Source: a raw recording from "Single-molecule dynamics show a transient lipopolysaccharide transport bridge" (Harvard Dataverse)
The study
The authors label one subunit at a time (LptA, B, C, D or E) of the machine that carries LPS from the inner to the outer membrane of bacteria (inferred to be live Escherichia coli). They film single molecules by TIRF microscopy, which lights only the side of each cell next to the coverslip. Fast recordings are for tracking; slower ones, like this, are for spot lifetimes. Other recordings vary LptC or inhibit LpxC.

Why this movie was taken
It is one of several lifetime recordings of untreated cells for Figure 3a. Grey is LptC, the subunit anchored in the inner membrane; tag and dye are not stated. Single panel, no stimulus recorded, cell outlines not shown. It holds the first 150 of 400 frames, 0.50 s apart (0 to 74.8 s). A spot-rich 30.7 µm square was enlarged to 0.080 µm per pixel, smoothed and background-subtracted, with fixed contrast and no bleach or drift correction. Brightness and spot counts cannot be compared between movies. Spots may also vanish by bleaching, blinking or leaving the lit zone; some may be dye on the glass.

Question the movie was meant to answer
How long does each LptC spot stay visible in one place, and how does it behave before it is lost?

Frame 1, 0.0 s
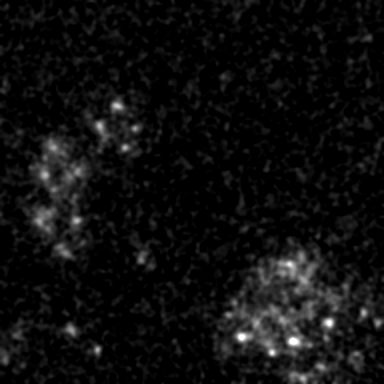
LptC is one link in the protein bridge that carries LPS across the cell envelope of bacteria, here probably *E. coli*. From other work, the ATPase LptB drives LptFG to pull LPS out of the inner membrane. LPS then passes to LptC, along periplasmic LptA, and into the outer membrane through LptDE. LptC is held by a single transmembrane helix, which can pack against LptFG. A free LptC should therefore diffuse in the inner membrane, whereas one in a complete bridge should be nearly fixed, because it is tethered to slow-moving LptDE. The experiment asks how long LptC stays in one place, a possible readout of bridge lifetime.

At this first moment, labelled LptC seems to be in two states. A few molecules form compact, bright spots, most clearly three or four at one side of the largest patch, and these are candidates for held LptC. Around them lies a fainter, mottled haze, probably mobile or out-of-focus LptC, or many overlapping molecules, plus cell autofluorescence. The patches span several micrometres, so they are probably groups of cells, though no outlines confirm this. Isolated spots outside them could be dye on the glass. One frame cannot show binding; persistence in place must test it.

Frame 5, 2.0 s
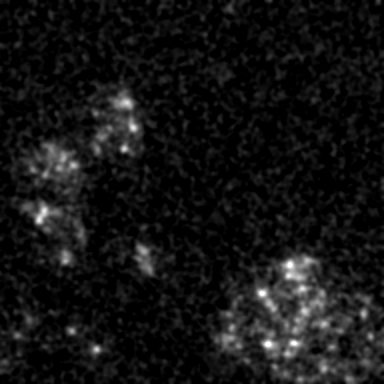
LptC is already sorting by persistence rather than brightness. One spot at the patch's free edge, modest at first, stays in place in every frame over these 2 s, as does one of the four bright spots noted earlier, though dimmer. The left-hand and upper patches also hold fainter spots that keep one place throughout. All fit LptC held against diffusion, perhaps by a bridge. At least two of the other bright spots fade to about half by 0.5 s and are gone by 1.5 to 2.5 s, so calling them held was premature. They may have diffused off, bleached or blinked. Between these extremes, a spot on the patch's shoulder lasts from 0.5 to 1.0 s, and a very bright one with a streak through it appears only at 1.5 s.

The small isolated patch alternates between a compact blob and a rod-like streak about 3 µm long. It is probably a single cell, with LptC moving through its membrane during each exposure. Two lone spots away from the large patches also stay put, but stuck dye would do the same.

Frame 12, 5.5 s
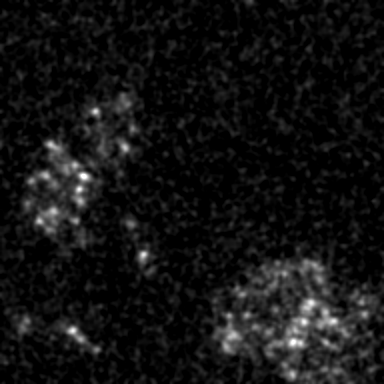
The free-edge LptC now completes a dwell that can be timed: it sits in the same place and stays bright through 4.5 s, then is absent at 5.0 and 5.5 s, leaving only haze. It therefore remained for at least 4.5 s and did not drift before it was lost. Release into fast diffusion or single-step bleaching could each produce this abrupt end. The surviving member of the original bright group still flickers in place at 5.5 s, probably in a longer-lived bound state, though neighbours crowd it. A shoulder spot instead smears at 3.0 s and is gone by 4.0 s, which may be LptC coming loose.

In the small isolated cell, a faint streak at 3.0 s gives way to a compact spot that holds from about 4.0 to 5.5 s, perhaps mobile LptC being captured.

The two lone spots become joined by a streak about 2.5 µm long from 4.5 s, so they probably mark one cell, making stuck dye less likely than I suggested.

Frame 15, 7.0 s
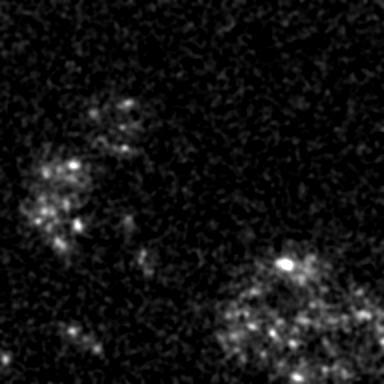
LptC is being gained and lost at separate sites of the largest patch. At its edge, a spot emerges from haze at 6.0 s, stays put and brightens sharply through 7.0 s. This fits LptC becoming held, but one anchored molecule should switch on in a step, so the climb suggests several molecules overlapping or a signal moving deeper into the lit zone. A blinking dye returning is also possible.

Deeper in the patch, three neighbouring LptC spots are bright at 6.0 and 6.5 s. By 7.0 s two have gone or nearly so, while the third, which is the survivor of the opening bright group, is still at its site after 7 s, though dimmer. Because neighbours differ, local release or bleaching explains the losses better than a general loss of focus.

In the small isolated cell, LptC's possible capture lasted about 2.5 s: the spot broadens at 6.5 s and leaves a faint smear at 7.0 s. That ending is more gradual than the free-edge one, perhaps LptC working loose.

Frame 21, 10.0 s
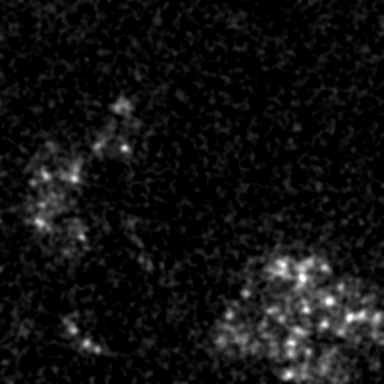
LptC at the edge of the largest patch changes site as the bright signal there is lost. The spot that built up to 7.0 s gives way at 7.5 s to one about 0.4 µm away, close to where the free-edge LptC had been held earlier, and this lasts to about 9.0 s before it merges into haze. Two or more neighbouring molecules explain this better than one fading in place. The branched streaks beside it at 7.5 s may be mobile LptC smeared along touching cells.

In the smaller upper patch, one LptC spot has kept its place in every frame since the movie opened while its neighbours shift or fade. That 10 s dwell, still running, is far too stationary for free membrane diffusion and fits a bridge-bound molecule.

LptC also lines up along narrow rows. In the presumed cell with the former lone spots, the signal remains a thin line and a middle spot holds from 8.5 to 10.0 s, which strengthens the one-cell reading. A similar row in the largest patch probably follows another cell: one of its sites is lit from 8.5 to 10.0 s, and the other has carried signal since the start.

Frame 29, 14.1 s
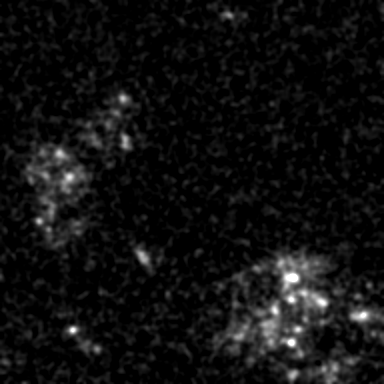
LptC in several places has now been held since the opening frame. The molecule in the smaller upper patch keeps its site through 13.6 s, and at 14.1 s its compact spot is replaced by a short bar. That may be LptC working loose or a second molecule lighting up alongside; the next frames should tell.

Deep in the largest patch, the surviving spot of the opening group still holds its position at 14.1 s while the surrounding pattern reshuffles. Its brightness varies without any shift in place, so the change is more likely to come from dye flicker or passing neighbours than from repeated release. Near the patch's edge, a signal absent at 12.6 s is intensely bright at 13.6 and 14.1 s. It outshines the other spots and is elongated, so it is probably several LptC close together.

Other stays are short: one LptC in the left-hand patch is bright only at 11.5 and 12.0 s. The small isolated cell regains signal, compact at 12.0 s but a streak again by 12.6 s, consistent with brief capture between spells of diffusion.

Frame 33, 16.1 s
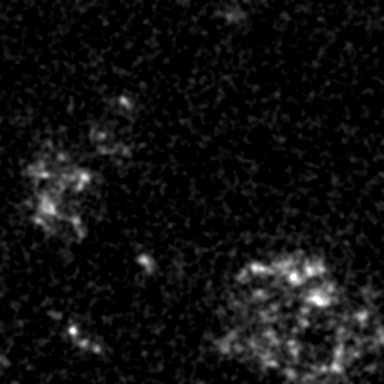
LptC in the smaller upper patch reaches the end of its long stay. It is last compact in place at 13.6 s; the bar at 14.1 s leaves a spot about 0.6 µm from the old site at 14.6 s, which nears it again as it fades and is gone by 15.6 s. The dwell therefore lasted about 14 s, and either LptC came loose and shifted briefly or a neighbour lit up as it was lost. The deep spot in the largest patch dims by roughly 40% between 15.1 and 15.6 s but stays at its site, as if one of two overlapping LptC had left or bleached.

The intense edge signal nearly disappears at 14.6 s, then returns at the site at 15.1 s and brightens through 16.1 s. Dye blinking on LptC that never left could do this, as could another LptC arriving. On the patch's shoulder, LptC persists but changes shape, suggesting several crowded molecules. In the presumed single cell, the LptC signal at one end nearly doubles at 14.1 s without moving and stays high, fitting a second LptC joining a held one, though stuck dye remains possible there.

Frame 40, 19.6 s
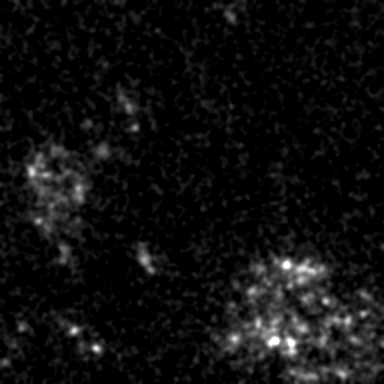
LptC now holds at two neighbouring sites deep in the largest patch, about 1.4 µm apart. One is the deep site occupied since the opening, dim until about 18.6 s and then restored in place. The other carries compact signal from 17.1 s through 19.6 s. That fits two separately held molecules or small groups, probably in bridges, and both dwells are still open.

The intense edge signal stays at its site through 18.1 s, about 3 s since its return, then weakens by 19.1 s. At 19.6 s a spot is bright about 1.2 µm away, near the free-edge site of the first dwell, so another LptC at a nearby site is likelier than blinking of the same one.

In the smaller upper patch, another LptC stays compact from 16.1 to 18.6 s, then becomes a faint streak, perhaps coming loose. The small isolated cell still shows streaks, consistent with mobile LptC, but from 17.1 s it also keeps a spot at one end.

In the presumed single cell, the bright end falls back to its earlier level at 17.1 s without moving. Loss of a second LptC after about 3 s would explain the matched rise and fall; dye photophysics could too. The opposite end brightens by 19.6 s.

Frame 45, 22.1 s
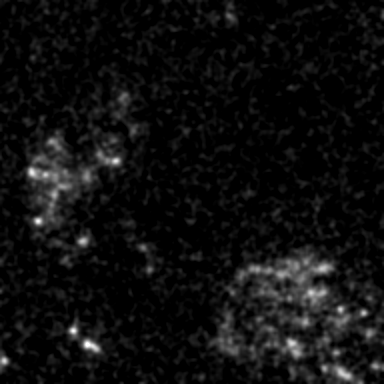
LptC lets go of one of the two neighbouring deep sites while the other keeps its signal. One stays compact through 21.6 s, a dwell of at least 4.5 s since 17.1 s, and is lost by 22.1 s with no clear drift beforehand. Its partner, the site lit since the opening, dims only at 20.6 s and is back in place at 21.1 s, so continued holding is likelier than fresh capture.

In the left-hand patch, LptC marks two fixed sites from 19.6 to 22.1 s, one of them occupied since the start. Both dim at 20.6 s, as does the presumed single cell; a dip shared between separate cells is more likely a brief focus or illumination change than release.

In that presumed cell, one end's LptC signal becomes a short bar from 21.1 s, its brightest part about 0.7 µm nearer the other end. A second LptC beside the first, or slow movement, could explain this; one stuck dye could not. The small isolated cell grows faint, but its weak end spot remains, so some of its LptC is still held while the rest is mobile or out of view.

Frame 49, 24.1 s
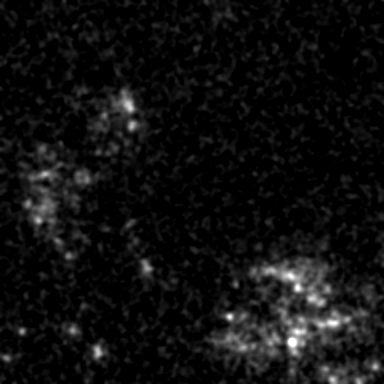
Held LptC now stands out more clearly in the largest patch. Its deepest bright spot has kept one site since the opening, now 24 s, and flares from 23.1 s; on top of a spot already there, the rise suggests another LptC beside it or a change in depth. Nearer the patch's edge, two LptC spots about 1.3 µm apart appear at 23.1 s. One holds through 24.1 s, while the other smears into a streak after 23.6 s, perhaps coming loose. Along a nearby row, LptC switches on at a compact site at 23.1 s; at 24.1 s it dims but does not leave, while a neighbour about 1 µm away, already bright at 23.1 s, takes over as the brighter of the two. Two molecules explain this better than one moving.

In the presumed single cell, LptC's short bar resolves into two spots; the inner one dims and is lost by 24.1 s while the outer stays. This favours two molecules over slow movement.

The small isolated cell keeps its end spot throughout, so LptC there is held while other molecules move past it.

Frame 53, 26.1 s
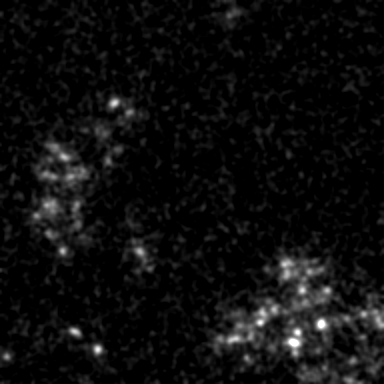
LptC ends one long hold and keeps others. In the left-hand patch, the edge LptC that had stayed at one site since the opening dims at 24.6 s and is gone by 25.1 s, a dwell of about 24 s that ended within about two frames without drift. Such a steady level and sharp end fit a single molecule that was released or bleached.

In the largest patch, the deepest spot has stayed put through 26.1 s since the start. A weaker site about 0.9 µm away is visible beside it from 24.6 s. Along a nearby row, the streak at 24.1 s becomes a line of compact spots at 24.6 and 25.1 s, perhaps as mobile LptC is captured along one cell. All but one fade or blur by 26.1 s; the survivor, lit since 23.1 s, stays bright and fixed, so row-mates are lost independently. At the free edge, LptC dims in place by 25.6 s and is gone by 26.1 s.

In the small isolated cell, one end's LptC stays bright through 25.6 s, then fades. A second site about 1.5 µm away is already visible at 25.6 s and brightens, so two molecules fit better than one moving. The presumed single cell's dimmed end recovers by 26.1 s, consistent with blinking or a depth change.

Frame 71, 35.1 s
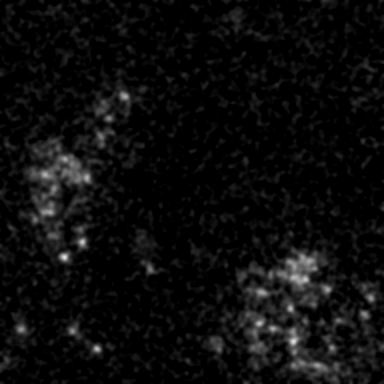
LptC now occupies several fixed sites in the largest patch for tens of seconds. The deepest site has carried signal for 35 s since the opening, and an outer row site for nearly as long. One between shoulder and centre, switched on near 23.6 s, stays compact through 35.1 s. In the left-hand patch another LptC is still at its opening site. Long-lived bridges could explain these; successive captures at one site could too, especially deep in the patch, where neighbours form a short row at 33.6 s.

On the shoulder, LptC appears intensely by 29.1 s, dims in place and is gone by 33.6 s, suggesting several molecules bleaching or leaving separately. The surviving row spot dims at 27.6 s, recovers in place by 28.1 s and is lost between 32.1 and 33.1 s, a dwell of about 9 s.

In the small isolated cell, LptC forms a line of spots about 4 µm long at 33.6 s, supporting the one-cell reading, and mostly fades by 35.1 s. The presumed single cell keeps LptC at both ends, each dimmer from 30.6 s; a shared focus change or separate loss of overlapping molecules could cause this.

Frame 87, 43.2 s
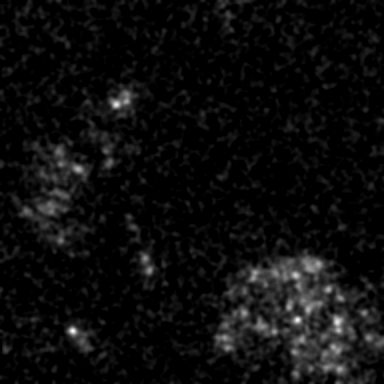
LptC ends two of its longest holds. In the presumed single cell, one end keeps LptC throughout, while the other, held since the opening, is last in place at 37.1 s, shifts about 0.5 µm at 37.6 s and is lost by 38.2 s, a dwell of about 37 s. In the left-hand patch, LptC that had also stayed at one site since the opening is lost by about 42 s. The deep site in the largest patch has compact signal through 42.7 s, then merges into haze at 43.2 s. All three fit long-lived bridges ended by release or bleaching, but successive captures at one site cannot be excluded.

At the largest patch's free edge, LptC is bright at the site of the movie's first timed dwell, in place to within about 0.2 µm. It holds from 37.6 to 41.2 s, then dims in place and is lost by 43.2 s, so this site is being used again. Deeper in, of two LptC spots about 1.4 µm apart at 41.7 s, one has been at its site for several seconds, while the other is bright only then, perhaps a brief capture.

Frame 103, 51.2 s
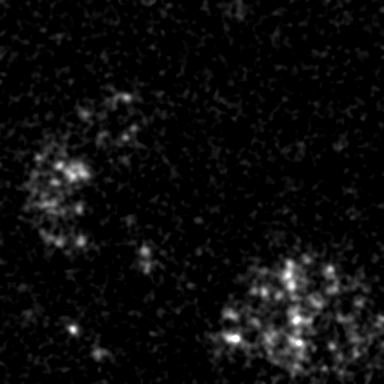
LptC ends two more long holds in the largest patch. An outer row site, lit since the opening, is last seen at 48.7 s, a dwell of about 49 s. The site between shoulder and centre, lit since about 23.6 s, is last clear at 50.2 s, after about 27 s. Both end without drift, within a frame or two, as release or bleaching of one molecule would.

Other places are used repeatedly. One site near the patch's upper edge carries LptC signal from 44.7 to 51.2 s, faint at 45.7 and 47.2 s but intense at 48.7 s, fitting another LptC joining a held one, or a change in depth. Deeper in, a compact spot at 43.2 and 44.7 s is missing from 45.7 to 49.7 s, then bright again at its site by 51.2 s, from fresh capture or blinking. LptC also forms a row about 3.5 µm long at 44.7 s, probably along one cell.

In the small isolated cell, LptC keeps the same end site while signal around it rearranges. The presumed single cell keeps LptC at one end, dimmed at 44.7 s but later restored; about 3 µm away LptC appears by 49.7 s, consistent with independent capture. In the left-hand patch, LptC is bright at one edge site at 45.7 and 47.2 s, then no longer stands out by 48.7 s.

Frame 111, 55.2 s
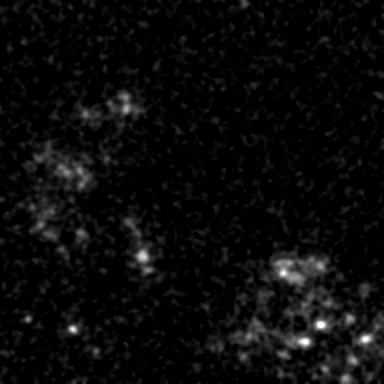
LptC in the largest patch turns over quickly around one longer-held place. Deep in the patch, the spot weakens at 51.7 s, recovers by 52.2 s and stays within about 0.3 µm to 54.7 s, though it is elongated at 53.7 s as if two molecules overlap; at 55.2 s it sits about 0.5 µm to one side, so a neighbour may have replaced it. At the upper edge, LptC fades into haze by 52.7 s, reappears at 53.2 s and by 53.7 s is brightest about 0.4 µm away before dimming in place, fitting a different molecule nearby. Between these sites, a streak at 53.2 s condenses into a bright spot at 53.7 s and is lost by 55.2 s, perhaps a capture of about 1 s.

In the small isolated cell, the end spot weakens from 52.2 s but does not leave, while streaks up to about 4 µm long suggest other LptC diffusing along it; a compact spot at 55.2 s is nearer mid-cell, so probably another molecule. The presumed single cell's opposite end loses LptC, while the steady end brightens and never moves. Stuck dye remains an alternative there, although similarly long holds have also occurred inside the patches.

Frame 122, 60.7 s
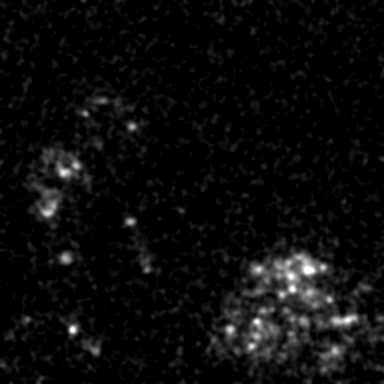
LptC makes many brief stays in the largest patch. Its three bright deep spots of 55.2 s are lost by 56.2 s, except for a dim bar near one of them. Another LptC spot holds one position at 56.2 and 57.2 s, and at 58.2 and 58.7 s signal sits about 0.8 µm away, more likely a neighbour than the same molecule. Near the patch's outer side, LptC is compact at 58.7 s, oblong at 59.7 s and a bar about 2 µm long at 60.7 s. It may be coming loose and diffusing along its cell, or molecules may have lined up beside it. At the upper edge, a spot seen at 58.2 and 58.7 s sinks into haze, then recurs at 60.7 s, fitting blinking or recapture. Many spots are still visible at 60.7 s, so bleaching has not exhausted the labelled pool, although the patches have dimmed.

In the small isolated cell, LptC becomes a streak by 57.2 s, with weak signal persisting at the long-used end; from 58.7 s a compact spot stands at the other end, about 4 µm away, probably a separate capture. The presumed single cell's steady end still never shifts, so stuck dye remains possible.

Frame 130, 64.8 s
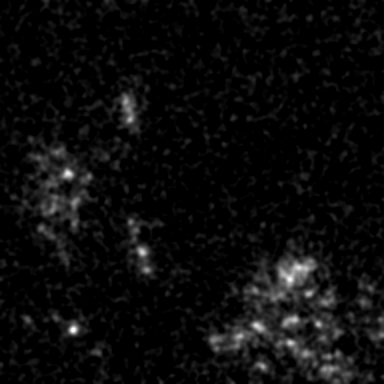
LptC settles into parallel holds in separate places. Deep in the largest patch, signal at one site, visible from about 60 s, flares as a bright doublet at 62.2 s and resolves by 63.3 s into one compact spot that stays put but dims through 64.8 s. Nearer the centre, another LptC has probably kept its site since about 59.7 s. Both dwells are at least 4 to 5 s and still open, fitting bridge-bound LptC.

On the shoulder, a compact spot at 60.7 and 61.2 s is replaced by a streak about 2 µm long at 62.2 s, perhaps LptC coming loose and diffusing along its cell. At the upper edge, two LptC spots flare at 63.3 s and are lost in haze by 64.3 s. The outer bar breaks into separate spots by 62.8 s, which favours several molecules along a cell over one coming loose.

In the small isolated cell, the far-end spot dims at 61.2 s but recovers in place by 61.7 s, so it was held or its dye blinked. A second LptC holds near mid-cell from 61.7 to 64.8 s, intense at 62.8 and 63.3 s. The presumed single cell's steady spot remains unmoved, so dye is still possible.

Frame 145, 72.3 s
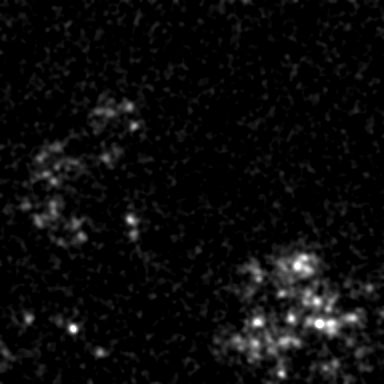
LptC in the largest patch mostly returns to sites it used before. One central site carries an intense spot at 66.3 s that fades over the next 1.5 s, a compact spot at 69.8 s, only haze at 71.3 s and a spot again at 72.3 s. Blinking of held LptC or repeated capture fits. About 2.2 µm away, LptC stays put from 69.8 to 72.3 s and becomes intense by 71.3 s, so more than one molecule may be there. The patch dissolves into haze around 68.3 s while the presumed single cell's steady spot stays sharp, so a local depth change, rather than general defocus, may contribute to these gaps.

In the small isolated cell, the mid-cell hold weakens by 66.3 s, but LptC at the far end keeps its site through 72.3 s, about 13.5 s since 58.7 s, dimming and recovering on the way. The presumed single cell's opposite end holds LptC from 65.8 to 69.3 s, shows a streak at 69.8 and 71.3 s, then a compact spot at 72.3 s, suggesting release, diffusion and recapture.

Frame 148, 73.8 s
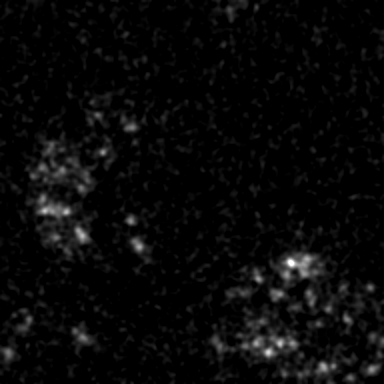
LptC lets go of several deep sites in the largest patch almost together. Three bright spots, including probably the intense one held since 69.8 s and its neighbour about 2.2 µm away, keep their sites at 72.8 s and are lost or sharply dimmed by 73.3 s. A fourth LptC close by stays put at 73.3 s and goes by 73.8 s. Independent release or bleaching is possible, but such synchrony suggests a local depth change. At the free edge, LptC is back by 72.8 s at the site it used at the start and again near 40 s, and it intensifies by 73.8 s, fitting a fresh hold at a reused place.

In the small isolated cell, the far-end spot keeps its site throughout, a dwell of about 15 s since 58.7 s. A faint streak near the other end at 72.8 s is followed by a spot about 2 µm from the held one, perhaps a capture.

The presumed single cell's bright end, fixed since the opening frame, is lost by 73.3 s after about 73 s, leaving a smear about 1 µm inward. Release would fit, but bleached stuck dye beside mobile LptC would look similar.

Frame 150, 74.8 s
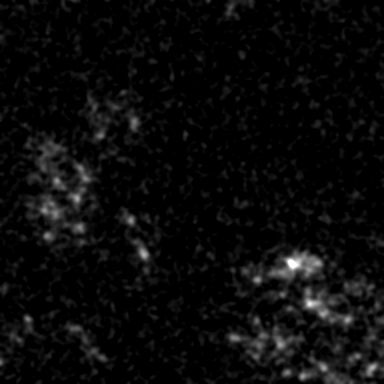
LptC is still being gained and lost as this excerpt ends, with several holds unfinished. At the largest patch's free edge, LptC stays fixed and remains intense, spreading slightly by 74.8 s. That dwell is at least 2 s, and overlapping molecules still fit. A neighbour about 1.6 µm away brightens at 74.3 s, then sinks into haze. Deeper in, LptC lights a row about 3 µm long within one frame, probably along one cell.

In the small isolated cell, the far end's LptC keeps its site to 74.8 s, about 16 s since 58.7 s. The second spot, which I suggested was a capture, is only a faint streak at 74.3 s, and signal then appears about 0.8 µm away. Mobile LptC or another molecule fits better.

The presumed single cell's long-used end shows a compact spot again at 74.3 s, dimmer than before, then only a thin line about 3.5 µm long remains. Its dye may have blinked at 73.3 s, or another LptC may have stopped there briefly. The line is consistent with LptC diffusing along the cell but cannot rule out dye for the earlier steady spot. Open dwells give only minimum lifetimes.

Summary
From other work, LptB powers LPS extraction from the inner membrane by LptFG. LPS then passes through LptC and LptA to LptDE in the outer membrane. LptC outside a complete bridge should diffuse; LptC within one should be nearly fixed, as other inner-membrane proteins become when coupled to outer-membrane partners (PMC5852019).

The frames support two behaviours: compact LptC spots that stay put, and streaks or haze that are probably mobile or overlapping molecules. Free-edge LptC stayed from 0.0 to 4.5 s, the upper patch's spot from 0.0 to about 14 s, and one in the left-hand patch from 0.0 to 24.6 s. A deep site in the largest patch kept signal from 0.0 to 42.7 s, an outer row site to 48.7 s, and the presumed single cell's two ends to 37.1 and 72.8 s. One site in the largest patch was lit almost throughout. Other stays lasted about 1 s, as at 53.7 s. The small isolated cell mixed streaks with end spots, its last hold running from 58.7 s to the end. Spots were still appearing at the end, although the patches had lost about a third to a half of their signal.

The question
The movie answers partly. Stationary LptC stayed visible from about 1 s to tens of seconds. Counting spots that stay within 0.2 µm, 39 stays lasted at least 8 s, and none did when the same spots were shifted at random by 0.5 to 1 µm. Of these, 21 began and ended within the movie, at 8 to 40 s. Two other untreated LptC recordings show the same long tail. Before loss, LptC usually kept its place, sometimes flickering or dimming, then vanished within a frame or two without drift (4.5 to 5.0 s; 24.1 to 25.1 s; 48.7 to 49.2 s). A minority smeared or shifted first (3.0 to 4.0 s; 6.5 to 7.0 s; 37.1 to 38.2 s), possibly LptC coming loose. These are not bridge lifetimes: many dwells are cut off by the start or end of the movie, flicker splits some, successive molecules or stuck dye could lengthen others, and bleaching, blinking or depth changes could end them.

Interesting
1. LptC reuses sites. The free-edge site is lit from 0.0 to 4.5 s, 37.6 to 42.2 s and 72.8 to 74.8 s, within about 0.2 µm. The upper patch's site, vacated near 14 s, is lit again from 31.1 to 32.6 s at a similar brightness. These could be lasting export sites, perhaps set by slow-moving LptDE. Confidence is moderate for recurrence, low for cause, because blinking could mimic it. Test with two-colour LptC and LptD, comparing recurrence with randomised positions.

2. Some LptC sites change brightness in steps without moving. One end of the presumed single cell nearly doubles from 14.1 to 16.6 s and then returns to its earlier level, and the deep site drops by about 40% at 15.6 s. Several bridges may cluster, or one complex may hold more than one LptC. Confidence is low, since depth, dye states and crowding also change brightness. Test with bleaching-step counts at sparse labelling and super-resolution imaging.

3. Both presumed single cells hold LptC near their apparent ends: about 2.5 µm apart in one, for 37 and 73 s, and about 4 µm apart in the small isolated cell. This may mean slower exchange near the poles. Confidence is low, because outlines are missing and one end could include stuck dye. Test with phase images, mapped dwells across many cells and unlabelled-strain controls.

